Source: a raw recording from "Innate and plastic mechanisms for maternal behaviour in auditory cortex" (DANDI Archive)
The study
Isolated mouse pups emit ultrasonic distress calls, and virgin females can learn to retrieve them while co-housed with a mother and litter. The authors imaged auditory cortex in female mice during tones, pup calls and calls morphed in tempo, asking how much sensitivity to calls is innate and how experience and oxytocin shape it.

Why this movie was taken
It belongs to a set from virgins co-housed with a mother and litter, in which slowed calls were played while oxytocin neurons were inhibited with halorhodopsin. That was earlier; this imaging was done 24 h after her first retrieval. Pup calls with altered inter-syllable intervals were played during recording, but sound times are not stored. In vivo two-photon imaging, one grey panel: synapsin-driven GCaMP6f in neurons, brighter as calcium rises with firing. The file lists strain C57BL/6. Clip 0 to 59.14 s, 232 frames about 0.26 s apart, from raw frames 1455-1688 of 2020. Three-frame running mean (0.8 s) blurs fast changes; 0.6 px smoothing; fixed contrast, gamma 0.7; enlarged 1.5-fold. No motion or bleaching correction. Scale not recorded; picture may be rotated or mirrored.

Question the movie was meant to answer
Does calcium in auditory cortex neurons change during playback of tempo-morphed calls, and if so in which cells and how?

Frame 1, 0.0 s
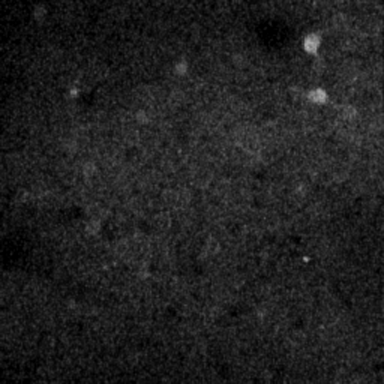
This is a patch of auditory cortex in a living mouse, where excitatory and inhibitory neurons, both able to express a synapsin-driven reporter, receive sound-driven input from the thalamus and from one another. When a neuron fires, calcium enters through voltage-gated channels and GCaMP6f brightens within tens to hundreds of milliseconds, then dims as calcium is pumped out. In other work, only a minority of these neurons respond to any one sound, so sparse, cell-specific flashes would be expected. The experiment asks whether, a day after this virgin's first retrieval, tempo-altered calls engage particular cells after earlier exposure to slowed calls with oxytocin neurons silenced.

At the start most of the network looks quiet: a few somata stand faintly above a diffuse haze, probably the combined signal of dendrites and axons in the neuropil. Two neurons near each other are far brighter, and a short process appears to leave the upper soma. They may be firing, or may simply hold more GCaMP or have persistently high calcium; their filled-looking somata make the latter possible, and only change over time can decide. An isolated bright dot is probably a process crossing the plane. The unlabelled dark patches are probably blood vessels, or cell bodies without reporter.

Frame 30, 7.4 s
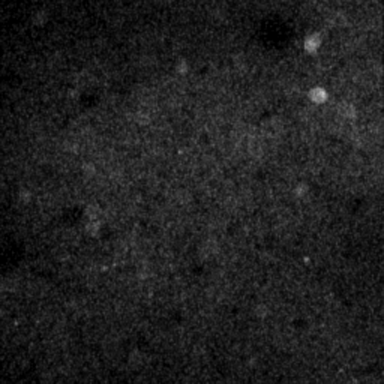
One neuron beside the dark patch at the left of the field probably fired at least one short burst: its soma lights up as a ring around a dark nucleus, peaking at 2.6 s, and loses more than half of that rise within a second. It then stays above its starting level, with a smaller second rise near 5.9 s, before settling by about 6.7 s. That time course fits GCaMP6f following a burst and a few later spikes, and the unfilled nucleus marks a cell with normally cytoplasmic sensor. Its adjoining neighbour brightens far less, so this looks like one cell's activity rather than a local wave. A fainter soma low in the field also flickers near 4.9 s, but weakly. Without sound times, none of these can be called a response to calls rather than spontaneous firing.

The bright pair behaves as two different cells. The upper one brightens by over half by 2.8 s, falls back by about 4.4 s and rises again, less, near 5.2 s, so it probably fires a little on top of its high baseline. The lower one holds steady within about a tenth, which favours high sensor or resting calcium there. The neuropil shows no clear shared rise, so no broad synchronous drive is evident.

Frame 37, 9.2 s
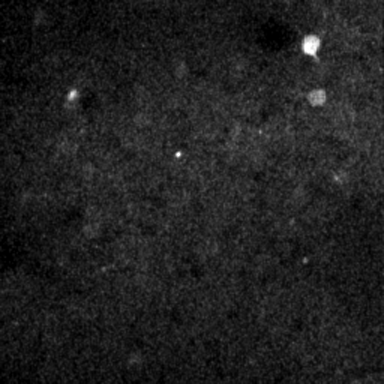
Several neurons or their branches have probably fired, in two steps rather than as one wave. From about 7.7 s a compact body beside the upper-left dark patch brightens, peaking around 8.2-8.7 s. Thin processes below and across from it emerge from the haze from 7.9 s and have largely faded by 9.2 s. Their shared timing suggests calcium entry through the dendrites or axon of one cell lying partly out of plane, though no continuous connection is visible.

Between 8.2 and 8.7 s the upper bright neuron surges and its process fills with signal, while a small spot in mid-field, probably a crossing process, also flares. The upper neuron is therefore active, so high sensor or resting calcium alone no longer explains it. Its neighbour does not brighten. The tissue shifts slightly at this step and some faint somata dim, so a change of plane may contribute, but not explain such selective rises. A sound trigger remains possible but untestable.

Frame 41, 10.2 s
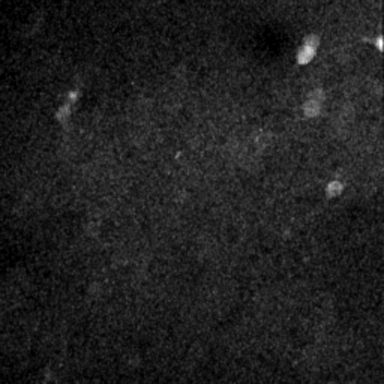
The brain moves under the objective between 9.7 and 10.2 s, probably because the mouse shifts its body or jaw, so most of what changes here is not calcium. The two bright neurons are displaced together in the same direction, and each appears doubled because the running average combines both positions. Their apparent dimming at 10.2 s is therefore not evidence that they fell silent. A bright neuron with a process enters at the right edge by the same displacement, while the small mid-field spots fade, suggesting that depth changed too.

The ring-shaped soma below the bright pair probably combines movement with real firing. A spot there brightens several-fold between 9.2 and 9.7 s, before the large displacement, while the lower bright neuron stays constant. The ring then appears where that spot would have moved, so the plane probably now cuts through the body of an already active cell instead of its edge.

Until the displacement, the upper bright neuron holds most of its surge, at more than three times its level near 8 s, without moving. That favours raised calcium rather than a change of plane.

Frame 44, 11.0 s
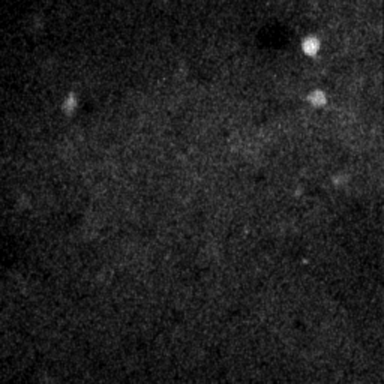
The brain settles back toward its earlier position, so this interval mostly reverses the movement rather than showing new firing. Both bright neurons lose their doubled outlines and return together to single, compact somata. The lower one regains its usual brightness as it does so, confirming that its dimming at 10.2 s was not a fall in calcium. The neuron at the right edge slips out of view over the same frames.

The upper bright neuron, once back as a single soma, is still more than twice as bright as just before its surge, while its neighbour is not. Its calcium therefore probably remains raised some two seconds after the burst.

The ring-shaped soma below the pair fades from 10.5 s to a faint smear at 11.0 s. It loses its dark nucleus as well as its brightness, whereas simple calcium clearance should leave a dimmer ring. The plane has therefore probably slid off the cell body onto its edge, with decay from real firing perhaps mixed in. Small spots nearby, probably crossing processes, come into view during the return.

The neuropil stays flat, so no shared sound-driven response is evident.

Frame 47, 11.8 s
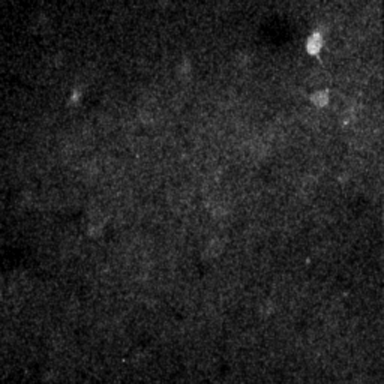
The brain is probably still sliding slowly in depth, so this interval shows different slices of the same neurons rather than clear new firing. Both bright somata drift sideways together by a small amount. The upper one stretches, and the thin process on the side facing its neighbour, probably a dendrite or axon, comes back into view and lengthens through 11.8 s while the soma changes little in brightness. Fresh calcium entry would be expected to lift the soma too, as it did when this process filled at 8.2-8.7 s, so here the process has more likely come into the plane. The soma itself stays far above its level before 8 s, so calcium from that surge has probably not yet cleared, or the cell is still firing.

The lower neuron dims modestly as a small bud appears at its edge, and the soma beside the upper-left dark patch shrinks from an elongated body to a small spot. Calcium decay could add to either, but it would not reshape a cell. Faint somata surface lower in the field, while the neuropil shows no shared rise.

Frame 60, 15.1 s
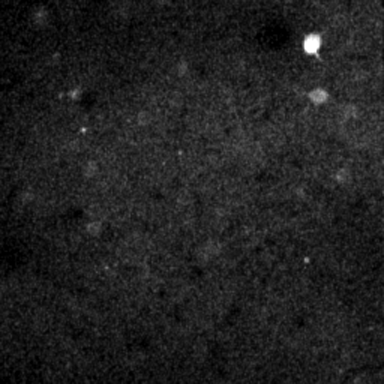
A neuron in the lower middle of the field probably fires, its calcium spreading through much of its dendritic arbor. Its soma emerges at about 12.0 s, the soma and several thin branches are clearest at 12.5-12.8 s, and the branches have mostly faded by 13.3 s, leaving a faint cell body. Calcium usually clears faster from thin dendrites, with their large surface for their volume, than from somata. The brain also shifts in depth: the lower bright neuron almost vanishes at 12.3 s and is largely back by 13.3 s. Because the arbor stays visible into that return, a plane change alone is less likely, though some branches may belong to other cells.

The spot on the soma below the bright pair also flares at 12.8-13.3 s, then fades over about a second to a dimmer level. Firing there is plausible, but this began as the plane returned.

The upper bright neuron shows a second process until 13.3 s, then its soma brightens by about half between 14.1 and 14.8 s. Its neighbour regains about a quarter of its brightness in the same step, so renewed firing and a plane nearer the cell centre probably both contribute. The neuropil shows no sustained shared rise, and no sound trigger can be assigned.

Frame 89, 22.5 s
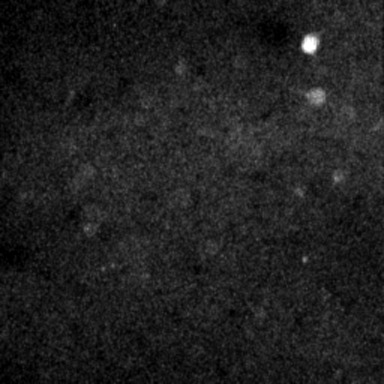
After several quiet seconds, at least three neurons probably become active within about a second and a half. Near 20.0 s long, thin branches light up on the left, around a hazy soma that brightens with them, peaks near 20.5 s and fades over the next two seconds. The branches are absent at 18.9 s and gone by 21.2 s. They follow different paths from those seen at about 8 s, and the neuron beside the upper-left dark patch stays dim, so a different cell has probably fired here.

The soma below the bright pair rises between about 18.9 and 19.5 s, most strongly at a spot on one side, holds until about 20.5 s and then dims through 22.5 s. That gradual decay, with the lower bright neuron steady and little displacement, favours firing.

The upper bright neuron, which had been fading since about 15 s, nearly doubles between 20.0 and 20.7 s and its process fills. Neither bright cell moves appreciably and the neighbour barely changes, so this is probably another burst; its soma then dims only slowly. The near-coincidence hints at shared input, but the neuropil shows no lasting shared rise and a sound trigger cannot be assigned.

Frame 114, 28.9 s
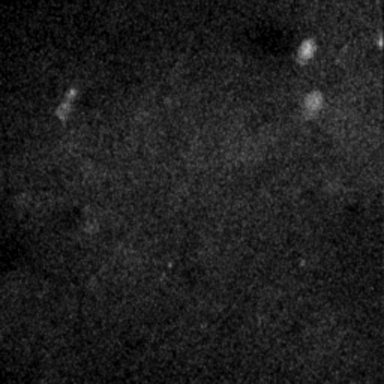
The neuron beside the upper-left dark patch probably fires twice, while most of its neighbours stay quiet. It goes from barely visible at 23.6 s to a compact bright spot by 24.3 s, with a thin process lighting below it. That process has mostly faded by about 25 s, then lights again at 25.6-26.1 s as the soma brightens further, and has gone by 26.9 s while the soma persists through 27.9 s. Faster calcium clearance from a thin branch could explain that order. The bright pair and faint somata hold their positions until 27.9 s, so these events are harder to blame on movement. The process follows the same path as the branch lit at about 8 s, which supports repeated activity in one cell.

The upper bright neuron loses about half of its brightness from 22.5 to 28 s while its neighbour stays steady, a slow recovery from its burst near 20.5 s. The soma below the pair keeps fading to near background by 25.6 s. A single punctum in the lower middle flashes near 28 s, perhaps an axonal bouton.

By 28.9 s the brain has moved again: both bright neurons shift and smear together, faint somata disappear, and a neuron reappears at the right edge, as at 10.2 s. The upper-left cell's new two-lobed shape therefore cannot be read as calcium spreading.

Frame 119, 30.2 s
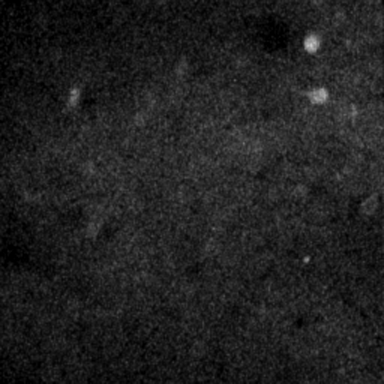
The brain slides back toward its earlier position, and most changes here follow that movement rather than new firing. Both bright neurons drift together in small steps from 29.4 s and regain compact outlines, while the right-edge neuron leaves view by 29.7 s, the same reversal as near 11 s. During this displacement the soma below the pair appears only faintly, although the tissue moved about as far, in the same direction, as at 10.2 s. Its bright ring then therefore probably needed real calcium as well as a new plane.

The upper-left neuron resolves from two lobes into one larger, brighter body at 29.2-29.7 s, with a faint process below, then shrinks to a small spot by 30.2 s. Its two-lobed look at 28.9 s was thus probably two positions averaged together. The later swelling and shrinkage track the displacement, so the plane probably cut deeper into the soma and then back to its edge; residual calcium from the firing near 25 s may have helped reveal it.

At 30.2 s a ring-like soma near the right edge begins to appear. The tissue is back where this cell was invisible before, so it may be starting to fire rather than merely entering the plane. The neuropil shows no shared rise.

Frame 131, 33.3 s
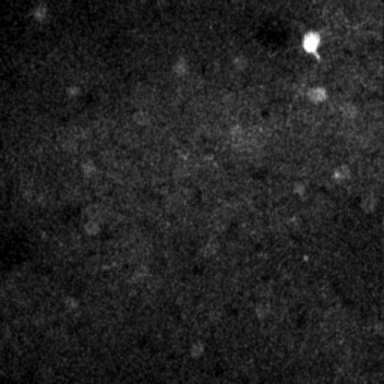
The upper bright neuron almost certainly fires a burst here, comparable with its surges near 8 and 20 s. Its soma changes little until 31.7 s, rises at 32.3 s, then brightens to the display limit by 32.8 s and is still bright at 33.3 s, more than three times its starting level, with signal filling the process that points toward its neighbour. That neighbour does not brighten and neither moves much, so a plane change cannot easily explain so large and selective a rise.

Other cells are active just before it. The ring-like soma near the right edge reaches full brightness at 30.5-31.5 s, around a dark nucleus, and loses more than half of it by 33.0 s with the tissue nearly still. That rise and decay fit a brief burst. In mid-field a beaded chain lights up from about 30.5 s, clearest at 31.0-31.5 s and nearly gone by 33.3 s, while a hazy soma beside it brightens. This is probably calcium in axonal varicosities or a thin dendrite. The spot on the soma below the pair flares at 31.7-32.3 s, as at 20 s, then softens.

Several cells thus become active within about two seconds, which hints at a shared trigger, but sound cannot be assigned. Faint somata also emerge elsewhere, probably as depth settles.

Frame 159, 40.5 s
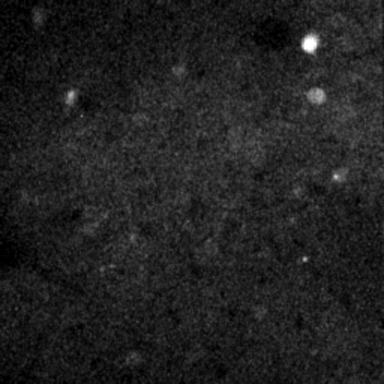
The neuron beside the upper-left dark patch probably fires again, strengthening the case for repeated activity in this cell. Its soma is nearly lost in the haze at 35.6 s, then is a compact bright spot by 36.9 s, when thin branches also light below it and toward mid-field along the paths seen at about 8 s. The branches have largely gone by 38.1 s while the soma stays bright, the same order as near 25 s.

The upper bright neuron stays near the display limit for over seven seconds, but not at a constant level. It declines slowly to 37.1 s, brightens by about a fifth at 37.4-38.1 s, then declines again, while its neighbour stays steady. Slow clearance interrupted by further firing fits this better than one held plateau, although clipping hides its true shape. Its process is faintest at 40.5 s, when the soma is also at a low point, so falling calcium could explain that.

The soma below the pair brightens again at about 33.8 and 36.9 s and most strongly at 39.7-40.2 s, with the tissue nearly still. This favours repeated firing over depth change. At 39.7-39.9 s separate puncta also flash, on the left and beside the lower bright neuron, perhaps axonal boutons. A ring-like soma beside the lower bright neuron peaks at 35.6 s, perhaps weak firing. The neuropil shows no shared rise.

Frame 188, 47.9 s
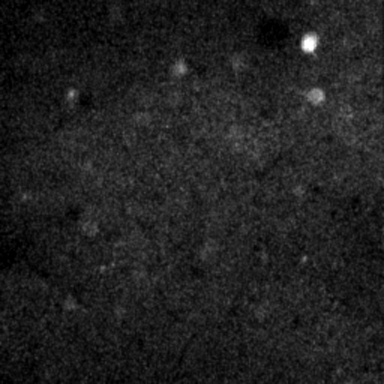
Three neurons probably burst within about two seconds. From 40.7 to 41.5 s the upper bright neuron brightens by about a third, and its process fills again, without moving, so this is renewed firing. The upper-left neuron peaks at 41.2 s with its familiar branch lit, then dims through 45.3 s. Then the lower-middle neuron fires: thin branches appear on all sides from about 41.7 s, are brightest near 42.2 s, and are almost gone by 43.5 s, while its soma peaks at 42.5 s and fades slowly. The order again fits faster clearance from thin processes. The branches match several seen near 12.8 s, so this is probably the same cell, now with most of its visible arbor filled. The bright pair barely moves, so movement cannot easily explain it. A hazy soma in mid-field with a short process beside it also brightens near 42 s. This clustering hints at shared input.

The upper bright neuron stays clipped to 47.9 s, about 15 s in all, but rises again within that time, which favours repeated firing with slow clearance. The soma below the pair fades away. From 44.8 s an upper-middle soma more than doubles by 45.3 s and stays well above its earlier level through 47.9 s. It probably fires, though a small shift at its onset may add.

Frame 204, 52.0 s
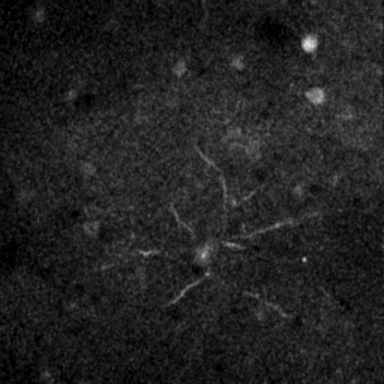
A neuron in the lower middle of the field almost certainly fires a strong burst, giving the clearest view yet of its arbor. Its soma is a faint haze until 50.7 s. Traces of branches appear beside it at 51.2 s, and by 52.0 s the soma and branches radiating on all sides are lit. Back-propagating spikes opening dendritic calcium channels would explain this near-simultaneous filling. Gaps probably mark where branches leave the plane. The bright pair hardly moves, so movement cannot easily explain it. This is probably the cell active near 12.8 and 43 s; a radial arbor fits pyramidal basal dendrites or a multipolar interneuron.

Near 49.2 s, thin branches briefly light below the upper-middle somata, and the right-hand soma brightens through 49.9 s before weakening, suggesting separate, smaller firing. The upper bright neuron finally dims by 52.0 s with little displacement, probably calcium clearance after prolonged activity. The neuropil stays flat; no sound can be assigned.

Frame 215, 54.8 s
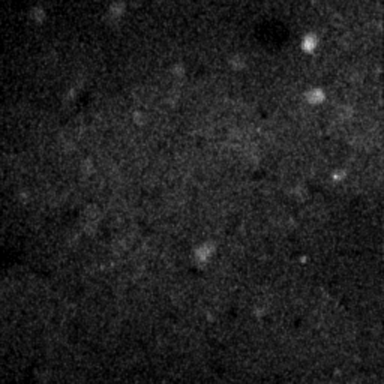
The neuron in the lower middle of the field is now recovering from its burst, pumping calcium out of its thin branches faster than out of its soma. The arbor is still bright at 52.5 s, has lost about half its signal by 53.0 s and is nearly gone by 54.3 s. The soma peaks slightly later, near 52.7 s, and at 54.8 s still keeps about three-fifths of its rise. A short branch close to the soma and the lower-left branch outlast much of the long outer ones, perhaps because thicker dendrites clear more slowly. The soma holds its place and the bright pair barely moves, so clearance is the main explanation.

Beaded fragments light near the tip of the upper branch at 53.3-53.8 s, as the rest of the arbor fades. They lie where part of the beaded chain lit near 31 s, so a separate process may be active there again, although small depth drift remains possible. The spot on the soma below the pair returns from 54.0 s and is still brightening at 54.8 s, without displacement, so renewed firing of that cell is likely. The upper bright neuron stays below its earlier peak. The neuropil shows no shared rise.

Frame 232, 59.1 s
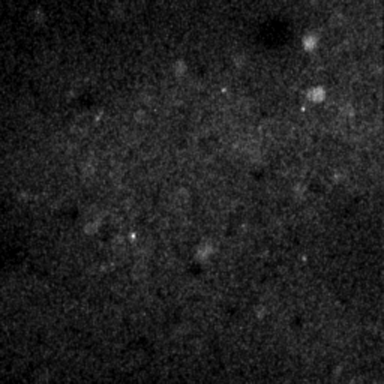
The network ends mostly in recovery. The lower-middle neuron is still clearing calcium from its burst: its branches are gone and its soma falls to about a quarter of its rise by 57.6 s, then brightens slightly again by 59.1 s. The slow tail fits a large calcium load, and the small late rise perhaps a few further spikes or depth drift. The upper bright neuron also dims further while barely moving, close to its level at about 8 s, so its long activity is subsiding; its lower neighbour stays steady.

The spot on the soma below the pair keeps brightening to a peak at 55.8 s, then loses most of that rise by 57.6 s. A rise and fall over about two seconds each, with the tissue still, favours a cellular calcium transient over a plane change.

An isolated punctum in mid-field peaks at 56.3 s. Then several puncta far apart, beside the lower bright neuron, in the upper middle and on the left, light almost together at 58.4-58.9 s; the left one also flashed near 39.7 and 49.5 s. These are probably axonal boutons or crossing dendrites, and their shared timing could mean one axon or common input, which is a guess. The neuropil stays flat. Across the movie, activity is sparse and cell-specific, but without sound times none can be tied to calls.

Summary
Auditory cortical neurons convert synaptic input into spikes; spikes open calcium channels, GCaMP6f brightens, and pumps then restore resting calcium. Here that cycle ran in a few neurons at a time over a nearly flat neuropil. A neuron on the left probably fired near 2.6 s. The cell beside the upper-left dark patch probably fired near 8, 24, 26, 37 and 41 s, lighting the same nearby branches, which faded before its soma; a different cell lit branches on the left near 20 s. The upper cell of the bright pair burst repeatedly, at 8.2-9.2, 20.0-20.7 and 32.3-33.5 s and again near 38 and 41 s, with slow declines between, while its neighbour stayed fairly steady apart from movement. A soma near the right edge fired near 31 s. A lower-middle neuron fired near 12.8, 42 and 52 s, lighting a radial arbor; after the last burst its branches cleared within about 2.5 s, its soma more slowly. Brain movement at 9.7-12.5 s and 28.9-30.2 s mimicked or hid other changes.

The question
The movie answers the question partly: calcium does change in some neurons during the recording, but nothing here links those changes to calls. The best evidence is the upper bright neuron's rises (about fourfold at 8.2-9.2 s, nearly twofold at 20.0-20.7 s, more than threefold at 32-33.5 s), the lower-middle neuron's bursts at 42 and 52 s, the upper-left neuron's repeats on one set of branches, and the right-edge soma near 31 s, because nearby tissue barely moved. The soma below the bright pair probably fired several times. Many other visible somata show no convincing transient. Several cells were active within about two seconds near 20, 31-32 and 41-42 s, which could reflect sounds or spontaneous network events. Without sound times these cannot be separated, and effects of tempo, retrieval experience or oxytocin-neuron inhibition cannot be judged from this single clip.

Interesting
1. The upper bright neuron was raised from about 8 s to 28 s and again from 32 s to about 55 s, in repeated steps, each followed by a decline over several seconds, far slower than GCaMP6f's usual decay after a few spikes. This could mean continued firing, or slow calcium clearance in a cell with high sensor expression or poor health. I am confident of the repeated rises, not of why the declines are slow; clipping hides the peaks. Unclipped raw traces and targeted electrical recording would separate these.

2. The lower-middle neuron filled branches on all sides nearly together, suggesting back-propagating spikes. The weaker burst at 42 s lit essentially the same branches, at about half the signal of the one at 52 s, so invasion did not visibly fail in the weaker event. Whether this holds outside the imaged plane is unknown. Fast volumetric imaging of sparsely labelled cells, with somatic recording, would test it.

3. The soma below the bright pair, brightest at a spot on one side, flared near 9.7, 13, 20, 32, 34, 40 and 55.8 s, often fading over seconds. Except near 10 and 13 s the tissue was nearly still, so repeated firing is likely; at 10.2 s movement briefly showed its whole ring. Whether the bright spot is a dendrite base, a contacting bouton or the edge of the cell in the plane is open; a static red marker and z-stacks would distinguish these.

